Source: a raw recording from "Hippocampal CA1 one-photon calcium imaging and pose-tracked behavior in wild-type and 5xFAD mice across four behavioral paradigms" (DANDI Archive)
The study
A shared collection of 201 miniscope sessions from 47 mice, made for asking how hippocampal CA1 cells represent place, movement, objects and context across days, genotypes (wild type, 5xFAD) and treatments (saline, MK-801).

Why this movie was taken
It is one recording of many, not chosen for what it shows. Wild-type male mouse H01, 7 months old, explores a round 98 cm arena with a plain control floor, first of two sessions; no drug is mentioned. GCaMP6s in dorsal CA1 brightens as calcium rises; it is imaged one-photon through a GRIN lens. Left: fluorescence. Right: local dF/F above each pixel's 30th percentile, diffuse background removed, black 0 to white +13.6%, so field-wide changes show only on the left. Pixels 2.53 µm. The clip lasts 59.52 s, from 127 s into the session; each of 169 frames averages 7 raw frames (about 0.35 s), so faster changes are blurred. Rigid motion correction; no bleaching correction; lossy compression. The animal is not shown. Scored behaviour: rearing 8.8-9.3 and 51.3-53.1 s; centre zone 2.8-5.1, 9.6-12.7, 19.4-22.9, 35.6-37.5 and 39.8-40.7 s, otherwise mostly by the wall; mean speed 1-22 cm/s, slowest at 48-50 s.

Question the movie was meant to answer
Which spots in the CA1 field change brightness, when, and does this relate to the mouse's position, speed or rearing?

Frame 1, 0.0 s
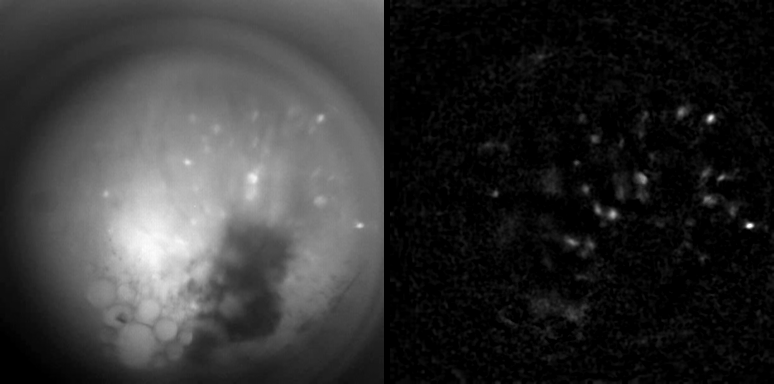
Dorsal CA1 is a thin sheet of pyramidal neurons in which each cell fires in brief bursts. In other work, many of these cells fire when the animal crosses a particular place, and speed and behaviour modulate that firing. Spikes open voltage-gated calcium channels, and GCaMP6s reports the calcium that enters. Because it decays over a second or more, a bright soma may reflect spikes fired shortly before. Local interneurons restrain the network, so only a small fraction of pyramidal cells is normally active together. The movie asks whether that active subset changes with position, speed or rearing.

At the start, with the mouse outside the centre zone, probably near the wall, CA1 is sparsely active. Roughly twenty compact spots, probably somata, stand above their own low baseline, most strongly one near the lens edge and another in the upper field. They are scattered singly or in small groups, with no sheet-wide event. Softer patches may be out-of-focus cells or neuropil.

The dark region probably absorbs light, perhaps blood, so signals there could be hidden. The round bodies beside it are much larger than somata and are probably bubbles or droplets. The steady bright haze near them need not mean activity.

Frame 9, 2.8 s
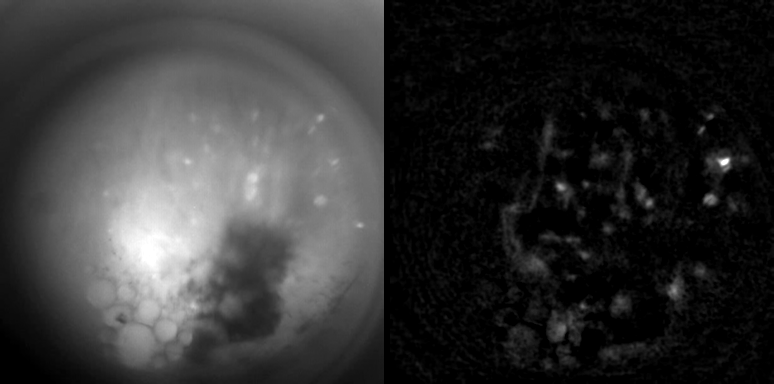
The active subset of CA1 has turned over in under three seconds, with cells firing in staggered bursts. By 0.4 s an elongated body above the dark region brightens together with tapering processes, and a compact spot at the end of its curved lower process peaks at 1.1 s. Both have largely faded by 2.5 s. The process could be a dendrite, perhaps of an interneuron lying in the focal plane, or two neighbouring cells could overlap; the delay does not show that one drives the other. In the haze, a second cell flares at 0.4-0.7 s with thin branches fanning out from it, probably dendrites filled by a strong burst, and the branches vanish before the body does.

The lens-edge cell's transient decays as its calcium is cleared, while a new cell near that edge flares at 2.8 s, just as the mouse reaches the centre zone. Place-related firing is possible, but one coincidence cannot separate it from speed or chance.

The bubble-like bodies brighten too, and faint vessel-like lines appear by 2.5 s, so part of the diffuse signal probably reflects focus, motion or blood flow.

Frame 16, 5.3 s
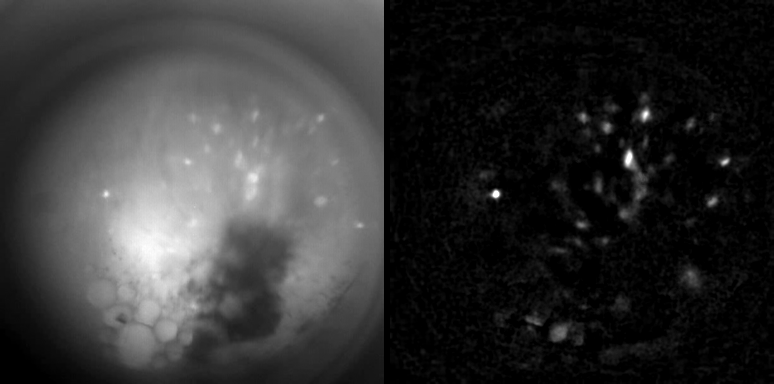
CA1 hands activity from one small set of cells to another as the mouse crosses the centre zone and leaves it at 5.1 s. An isolated cell on the far side of the field from the main cluster begins to rise at 3.2 s, is bright by 3.5 s and stays so through 5.3 s. Repeated spikes could sustain its calcium, although GCaMP6s's slow decay and the capped display leave its firing duration uncertain.

Beside the haze, one cell peaks near 3.5 s and fades as a neighbour brightens by 4.3 s, so even adjacent cells fire at different times. Several upper-field cells also strengthen. At 5.0 s a compact body above the dark region flares with a curved band below it, perhaps a neurite or overlapping cells.

These sequences fit place- or movement-related firing, but one crossing cannot distinguish them. The vessel-like lines largely fade by 4.6 s while somatic transients continue, supporting separate origins.

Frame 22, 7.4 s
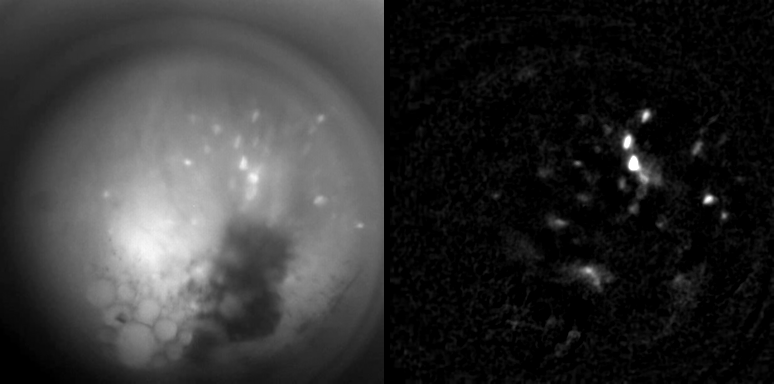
CA1 replaces its active subset again after the mouse leaves the centre zone. The isolated far cell dims from 5.7 s and is nearly gone by 6.4 s, as expected if its burst has stopped and calcium is being cleared. Its activity roughly spanned the crossing, so it may be centre- or path-related, but one crossing cannot show this.

Above the dark region, firing passes among close neighbours. The compact body fades by 6.0 s as the cell just above it rises and stays bright. A lower cell flares at 6.7 s, and by 7.4 s a body beside or overlapping the original one is brightest. The curved band breaks into separately timed spots, which favours overlapping cells over one neurite. A cell near the lens edge also strengthens from 6.4 s.

Soft patches beside the dark region wax and wane, one from 6.0 to 7.1 s and another at 7.4 s. They are probably out-of-focus cells or neuropil, though tissue motion is possible. No rearing is scored here, so rearing cannot explain this turnover. The mouse averages only about 3 cm/s from 6 to 8 s, so strong bursts do not need fast running.

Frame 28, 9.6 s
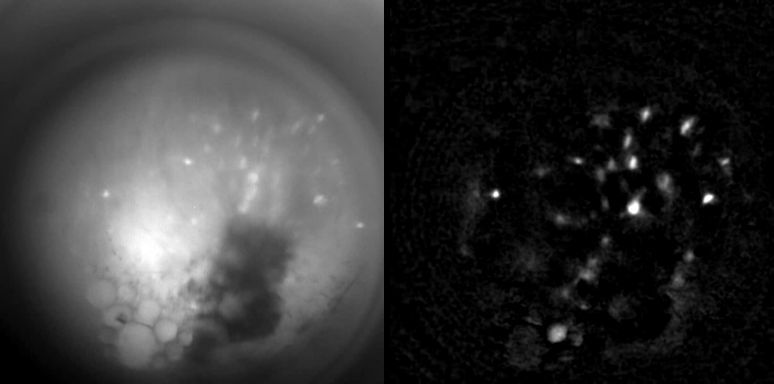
CA1 recruits a new leading cell while the previous pair winds down. The two cells above the dark region dim gradually from about 8.1 s, probably because their firing has slowed and calcium is being cleared. A cell nearer the dark region begins to rise at 8.1 s, flares by 8.5 s and stays bright through 9.6 s. Its rise precedes the rear scored at 8.8-9.3 s, so rearing did not start this activity, though preparatory movement could contribute.

The isolated far cell also returns by 8.5 s, about a second before the mouse enters the centre at 9.6 s. This weakens a strict centre-zone explanation for its firing; a path, approach or movement signal remains possible.

During and just after the rear, a cell in the upper field near the lens edge strengthens, and two others near that edge recover: the one that strengthened at 6.4 s, and more weakly the one that flared at 2.8 s. The cell at the very edge that was bright at the start stays silent. At 9.6 s, however, a bubble-like body and patches bordering the dark region brighten too, so tissue motion or focus may contribute to the fainter, widespread changes.

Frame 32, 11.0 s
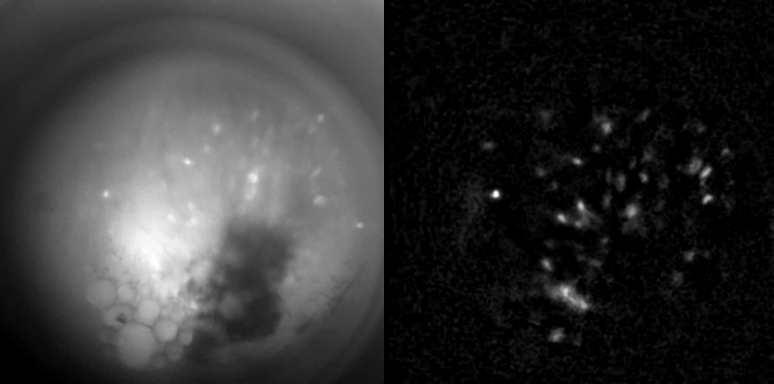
CA1 shifts its active subset during this centre visit: many upper-field cells quieten while a group beside the haze becomes active. The leading cell above the dark region fades by 11.0 s, as expected if its firing slows and calcium is cleared. Near the lens edge, the cell that had strengthened at 6.4 s dims more gradually, while two spots just above it strengthen between 10.6 and 11.0 s. Beside the haze, one cell peaks near 10.6 s and a close neighbour emerges by 11.0 s, so their firing is probably staggered.

The isolated far cell stays bright throughout. Its activity on both centre visits strengthens an association with this part of the mouse's path, but its early start and two visits cannot establish a place field.

An elongated patch between the bubbles and dark region brightens from 9.9 s and is strongest at 10.6-11.0 s. It may contain overlapping cells or a process, but tissue motion at this high-contrast border could also produce it.

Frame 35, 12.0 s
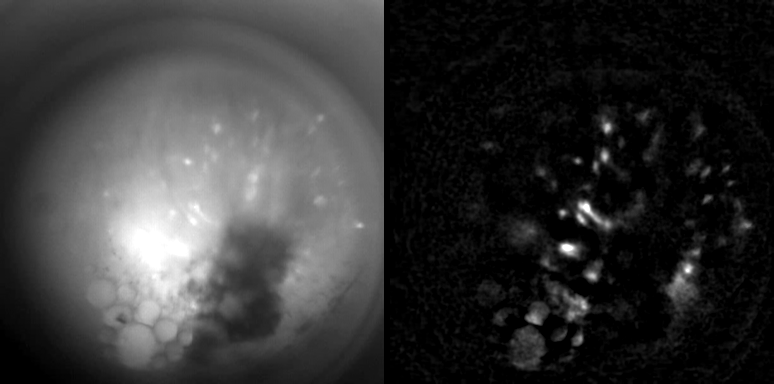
CA1 shifts activity toward the cells above and beside the dark region, and the isolated far cell drops out. That cell dims by 11.3 s and is nearly gone by 11.7 s, although the mouse stays in the centre until 12.7 s, so it does not signal the whole zone. It may mark one stretch of the path, but the drop is quick for GCaMP6s, so a focus shift may have added to calcium clearance.

Above the dark region, a cell flares at 11.3 s and its close neighbour at 11.7 s, showing staggered firing. By 12.0 s a thin extension from the first cell brightens too, perhaps a dendrite or an overlapping cell. Another cell beside the haze rises from 11.7 s and is strong by 12.0 s.

A patch across the dark region brightens with a compact spot inside it, possibly a soma amid neuropil. The haze and bubble-like bodies also brighten by 12.0 s, so motion or focus probably contributes to these diffuse changes.

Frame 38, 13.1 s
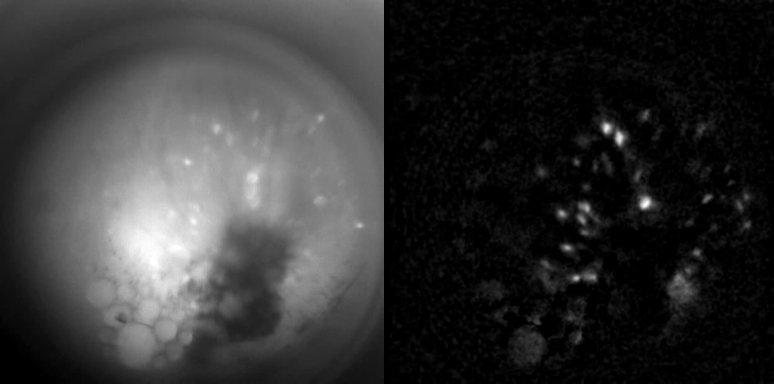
CA1 hands activity to two new cells as the mouse leaves the centre at 12.7 s. One, just above the dark region, is faint at 12.8 s and among the brightest by 13.1 s; the other, in the upper field, emerges beside an already active neighbour over the same two frames. Their rise fits outbound, path- or speed-related firing, but one exit cannot separate these.

Meanwhile, the cell with the thin extension and the cell beside the haze dim stepwise, as expected if firing slows and calcium is cleared. The extension is almost gone by 13.1 s while its body still glows. Thin dendrites often clear calcium faster than somata, but an overlapping cell could explain this too.

At the dark region's edge, one cell peaks at 12.4 s. Across it, the compact spot fades while the surrounding patch persists, supporting a soma amid neuropil or out-of-focus cells. The haze and bubble-like bodies also dim, so focus or motion may exaggerate some declines.

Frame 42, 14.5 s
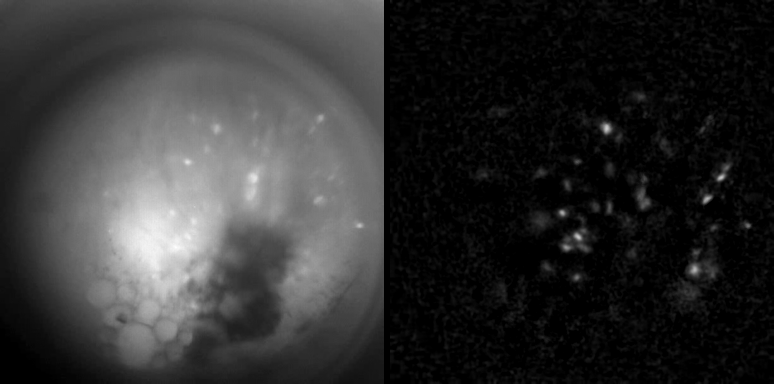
CA1 spreads activity toward the lens edge and across the dark region as the mouse moves on outside the centre zone, probably by the wall. The cell just above the dark region dims steadily after 13.1 s, as expected if firing slows and calcium is cleared. A neighbour flares at 13.5 s with a short curved extension, peaks near 13.8 s and is faint by 14.5 s, consistent with one brief burst. In the upper field, one of the adjacent pair fades while its partner stays bright, so they do not share one firing pattern.

Beside the haze, close neighbours join an already active cell one after another. Near the lens edge, one elongated cell is sustained and another flares at 14.5 s. Across the dark region, a compact spot, probably a soma, brightens beside the fading diffuse patch.

The bubble-like bodies quieten by 13.5 s while this turnover continues, so motion or focus is unlikely to explain it. No rear is scored; position and speed remain unseparated.

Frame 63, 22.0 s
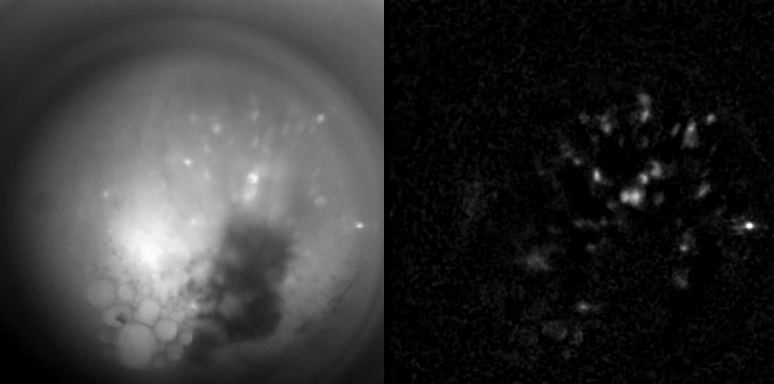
CA1 passes activity through several small groups as the mouse leaves the wall area and enters the centre at 19.4 s. The isolated far cell is active again by 15.2 s, over four seconds before entry, waxes and wanes through 20.5 s and is gone by 21.3 s, while the mouse is still inside. Its firing is therefore not tied to the centre zone; a path or movement signal remains possible.

Above the dark region, one cell peaks near 17.0 s as two adjacent cells beside the haze flare. Across the dark region, a cluster active at 15.6 s gives way to a single cell, intense from 17.7 to 20.2 s, then to a neighbour by 20.5 s. Thin extensions near the haze at 18.4 s could be dendrites, but bubble outlines appear then too, so motion may contribute.

Activity thins from about 19.5 to 21.6 s, although the mouse still averages 13-17 cm/s, so stopping does not explain this lull. A new pair above the dark region then lights up from about 21 s, while the very-edge cell bright at the clip's start builds from 19.8 s and is a leader by 22.0 s. No rear is scored, so rearing cannot explain this turnover, including the intense cell across the dark region.

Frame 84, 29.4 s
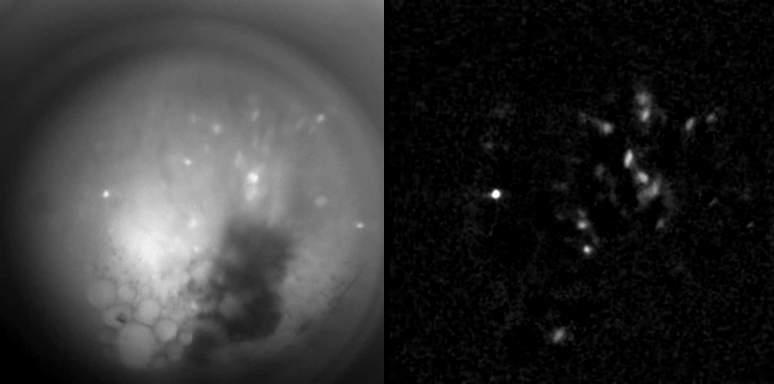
CA1 concentrates its activity into a few strong cells as the mouse leaves the centre at 22.9 s, then recruits a different group outside it. Above the dark region, two neighbours are intense at 23.4 s; the upper fades by 24.4 s, while the lower stays bright through 25.5 s and is nearly gone by 26.9 s, so their bursts probably differ in duration. An upper-field cell peaks at 24.4 s, and the lens-edge cell fades gradually as its calcium clears.

The isolated far cell is faint at 24.4-25.5 s but intense at 28.3-29.4 s, well outside any centre visit. This further weakens a centre-zone explanation, although a wall location, direction or speed could still matter. A thin process below it at 28.3 s may be a dendrite. Over the same second, the elongated cell and curved band above the dark region light up together, as they did at 5.0-5.3 s, when the far cell was also bright. These cells may belong to one group that is re-used in both zones, though two coincidences could be chance.

The diffuse patch in the haze builds from 26.6 s, peaks near 27.6 s and has gone by about 29 s. This calcium-like course suggests an out-of-focus cell, although lens-rim arcs at 26.9 s mean motion may contribute. A spot at a bubble at 28.3 s could be a cell's light bent by the droplet. No rear is scored here.

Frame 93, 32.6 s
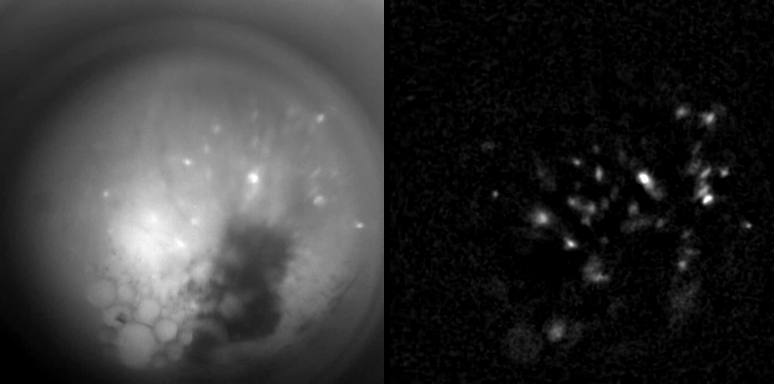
CA1 shifts activity from the upper field toward the haze and lens edge while the mouse stays outside the centre. At 29.8 s, a cell beside the dark region flares with thin branches reaching into the haze. The branches are nearly gone by 30.5 s, while the body fades over the next second or more. That fits a strong burst invading dendrites, which often clear calcium faster than the soma, though motion at this border could exaggerate the branches.

Above the dark region, one cell builds through 31.2 s and stays bright. Its lower neighbour peaks at 31.2-31.5 s and is faint by 32.6 s, so their bursts differ in length. Beside the haze, spots joined by curved strands brighten from 31.2 s, either neurites or overlapping cells.

The isolated far cell dips at 31.2 s, recovers, and is faint by 32.6 s, again without a centre visit, as lens-edge cells and two spots in the haze emerge. No rear is scored; position and speed remain unseparated.

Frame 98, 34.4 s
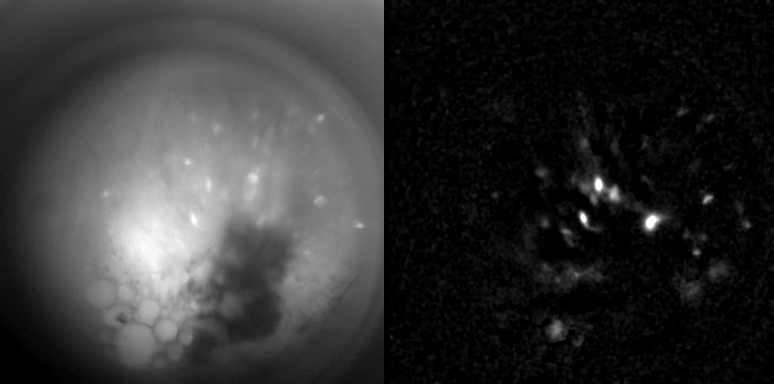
CA1 narrows its activity to a few strong cells in the seconds before the mouse enters the centre at 35.6 s. At the upper border of the dark region, a barely visible cell brightens by 32.9 s, is intense by 33.3 s and stays so through 34.4 s, probably sustained by repeated spikes. Its broad side extension shrinks by 34.4 s while the body remains bright, so it may be a dendrite or a briefly active overlapping cell.

Between the haze and upper field, three neighbours take turns: one flares at 33.3 s and fades by 34.4 s, as a lower one with a thin tail rises from 34.0 s and a third appears at 34.4 s. The previous leader above the dark region and most lens-edge cells dim as their calcium clears.

The isolated far cell is silent, and no rear is scored. Speckled haze and bubble signals at 34.0-34.4 s may reflect motion, but cannot explain these staggered bursts.

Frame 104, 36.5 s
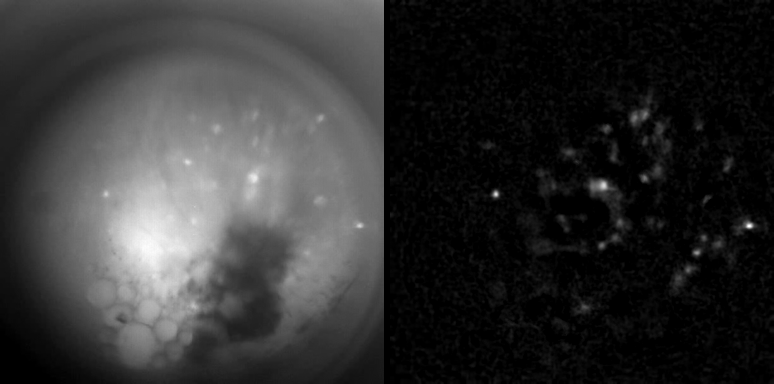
CA1 recruits more cells around centre entry at 35.6 s, then quietens within a second. Detectable spots double from about ten at 34.4 s to about twenty at 35.1-35.8 s, then fall back to about ten by 36.5 s. The mouse keeps moving at about 17 cm/s on average, so slowing does not obviously explain the drop. The recruitment begins before entry, so it cannot be a simple response to reaching the centre.

The cell that appeared at 34.4 s between the haze and upper field is the strongest through 35.4 s and then fades. The leader at the dark region's upper border dims stepwise from 34.7 s and is nearly gone by 36.5 s, as expected if its burst has ended and calcium is being cleared. An upper-field cell flares by 34.7 s with a short tail, then fades. A cell above the dark region peaks at 35.8 s and wanes within a second. Across the dark region, spots recruited from 34.7 s form a chain by 35.8 s, and the very-edge cell is rising strongly by 36.5 s.

The isolated far cell returns at about 35.1 s, before entry, and peaks near 35.8-36.1 s. It has now been active around all four centre visits, although its firing near 28-29 s still rules out a strict centre signal.

Lens-rim arcs at 34.7-35.1 s indicate motion, so fainter patches are uncertain. No rear is scored.

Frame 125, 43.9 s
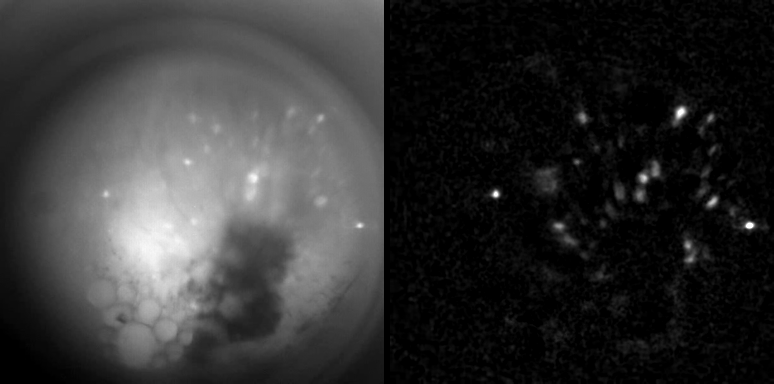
CA1 sustains a few cells while shorter bursts pass between others, as the mouse leaves the centre at 37.5 s and crosses it again at 39.8-40.7 s. The lens-edge cell is bright in every sampled frame through 43.9 s, across both zones, so it does not track centre occupancy; repeated spikes probably maintain its calcium.

Two adjacent cells between the haze and upper field flare at 37.6 s, then an elongated upper-field cell at 39.0 s, which is gone by 40.4 s. Above the dark region, one cell is intense at 41.5-42.5 s, after the exit, and much weaker by 43.9 s. Across the dark region, the lead passes from one cell to its neighbour by 40.4 s.

The isolated far cell dips at 37.6 s, is strong before and during the fifth visit, absent at 41.5-42.5 s and back at 43.9 s outside. It is active so often that some overlap with visits could be chance, weakening the earlier approach interpretation.

Bubble-like bodies brighten at 37.6 s, suggesting motion. No rear is scored.

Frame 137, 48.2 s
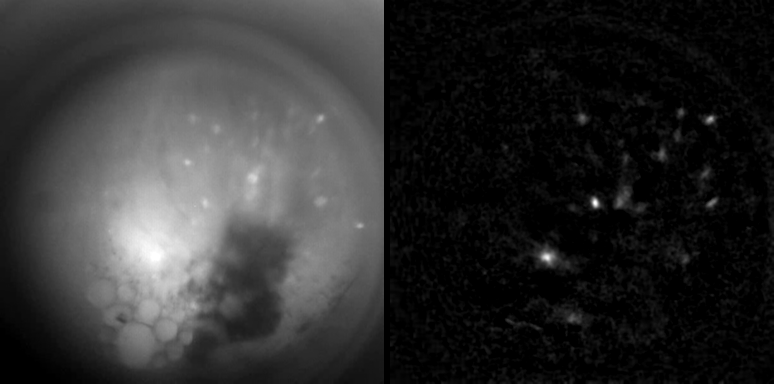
CA1 thins its active subset to a few cells as the mouse slows from about 15 cm/s at 44-46 s to 8 cm/s at 46-48 s. The long-active lens-edge cell stays bright through 45.3 s, then dims stepwise and is nearly gone by 46.8 s, as expected when sustained firing stops and calcium clears. The isolated far cell fades over the same period. The area of local activity drops to roughly a third of its 44-46 s level. The diffuse fluorescence under the lens also begins to sink after 46.1 s, to about 4% below its usual level by 48.2 s. Reduced locomotor drive and quieter neuropil could explain both, because the decline tracks the slowing. Strong bursts at 6-8 s came at only about 3 cm/s, however, so low speed alone does not silence these cells, and a change of focus or blood volume could dim the whole field.

Shorter bursts continue. Beside the haze, a body with a curved extension flares at 44.6 s and is faint by 46.1 s, either a cell with a dendrite or overlapping cells. Another cell near the lens edge is intense at 44.6-45.3 s and then wanes, and a body at the bubble border leads briefly near 45.7 s. New leaders emerge between the haze and dark region at 47.5 s, and within the haze at 48.2 s, where a halo suggests scattered light from a deeper cell.

Lens-rim arcs at 46.8 and 48.2 s suggest motion, which may exaggerate fainter losses. No rear is scored.

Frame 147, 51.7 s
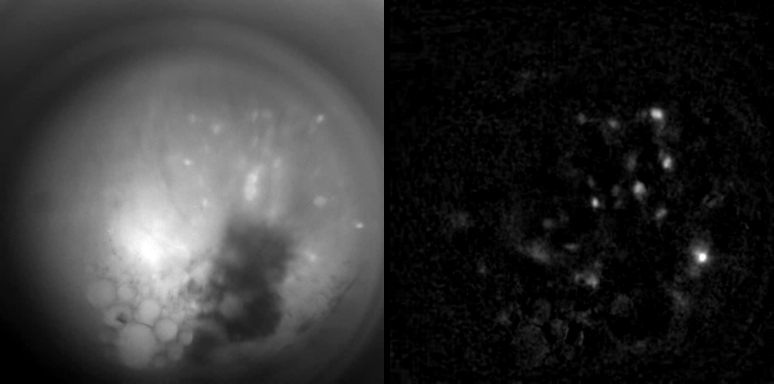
CA1 reaches its quietest point of the clip while the mouse moves slowest at 48-50 s, then recruits a broader subset as that stretch ends and a rear begins at 51.3 s. The diffuse fluorescence under the lens falls to about 5% below its usual level at 49.6 s, its lowest value, and recovers by 51.7 s. The image outside the lens stays steady at the low point, so the light source did not simply dim; quieter neuropil, blood volume or focus could be responsible.

Cells near the lens edge fade by 50.0 s, but two close neighbours between the haze and dark region take turns. The lower is bright at 48.2 s and lost by 49.2 s, as the upper flares with a tapering extension, probably a dendrite. By 50.7 s the upper has weakened and the lower fires again. Slow movement therefore thins but does not silence CA1. In other work, slow or still periods bring brief synchronous replay, but no sheet-wide brightening appears, and 0.35 s averaging could hide one.

Upper-field and above-dark-region cells emerge at 50.7-51.0 s, before the rear, so renewed or preparatory movement could contribute. A cell across the dark region is absent at 51.0 s but intense by 51.7 s. The same cell was intense at 17.7-20.2 s and 38.6-39.0 s without a rear and silent during the first rear, so it is not a dedicated rearing cell. Bubble outlines at 51.7 s suggest head motion, so fainter patches are uncertain.

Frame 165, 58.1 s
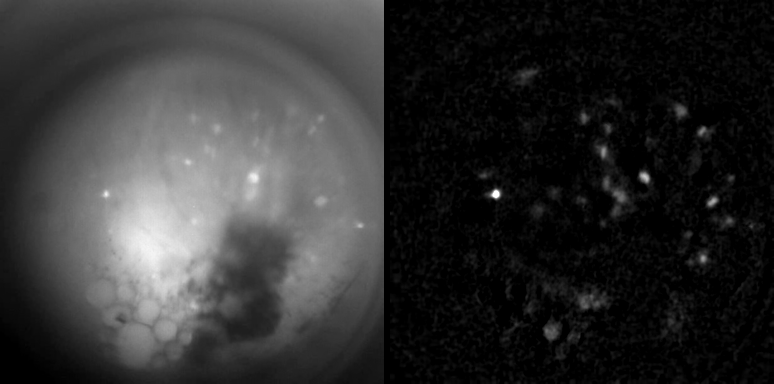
CA1 passes activity from a cell active during the rear to its neighbours, then to the isolated far cell. Across the dark region, the cell that lit up at the start of the rear stays intense at 52.8 s, before the rear ends at 53.1 s, and weakens by 53.5-53.9 s as the cell below takes the lead. It then brightens again at 54.2-54.6 s, as a third cell joins, and once more near 57.7 s, with no rear scored. Its firing therefore does not follow rearing alone.

Above the dark region, one cell peaks at 54.9 s and fades over about three seconds. At the haze border, a cell flares at 55.6-56.0 s with a thin curved extension; by 57.0 s the extension is gone and the body faint, fitting a brief burst. This same cell showed the same extension at 44.6 s, which strengthens the case for a dendrite over a chance overlap.

The isolated far cell, silent since about 46 s, reappears by 54.9 s and is intense through 58.1 s, without a centre visit, so centre occupancy is not required for its firing. It resumes as the mouse speeds up to about 7 cm/s, but position, direction and speed remain unseparated.

The bubble-like bodies brighten sharply at 52.8 s, so motion or focus probably altered the image during the rear.

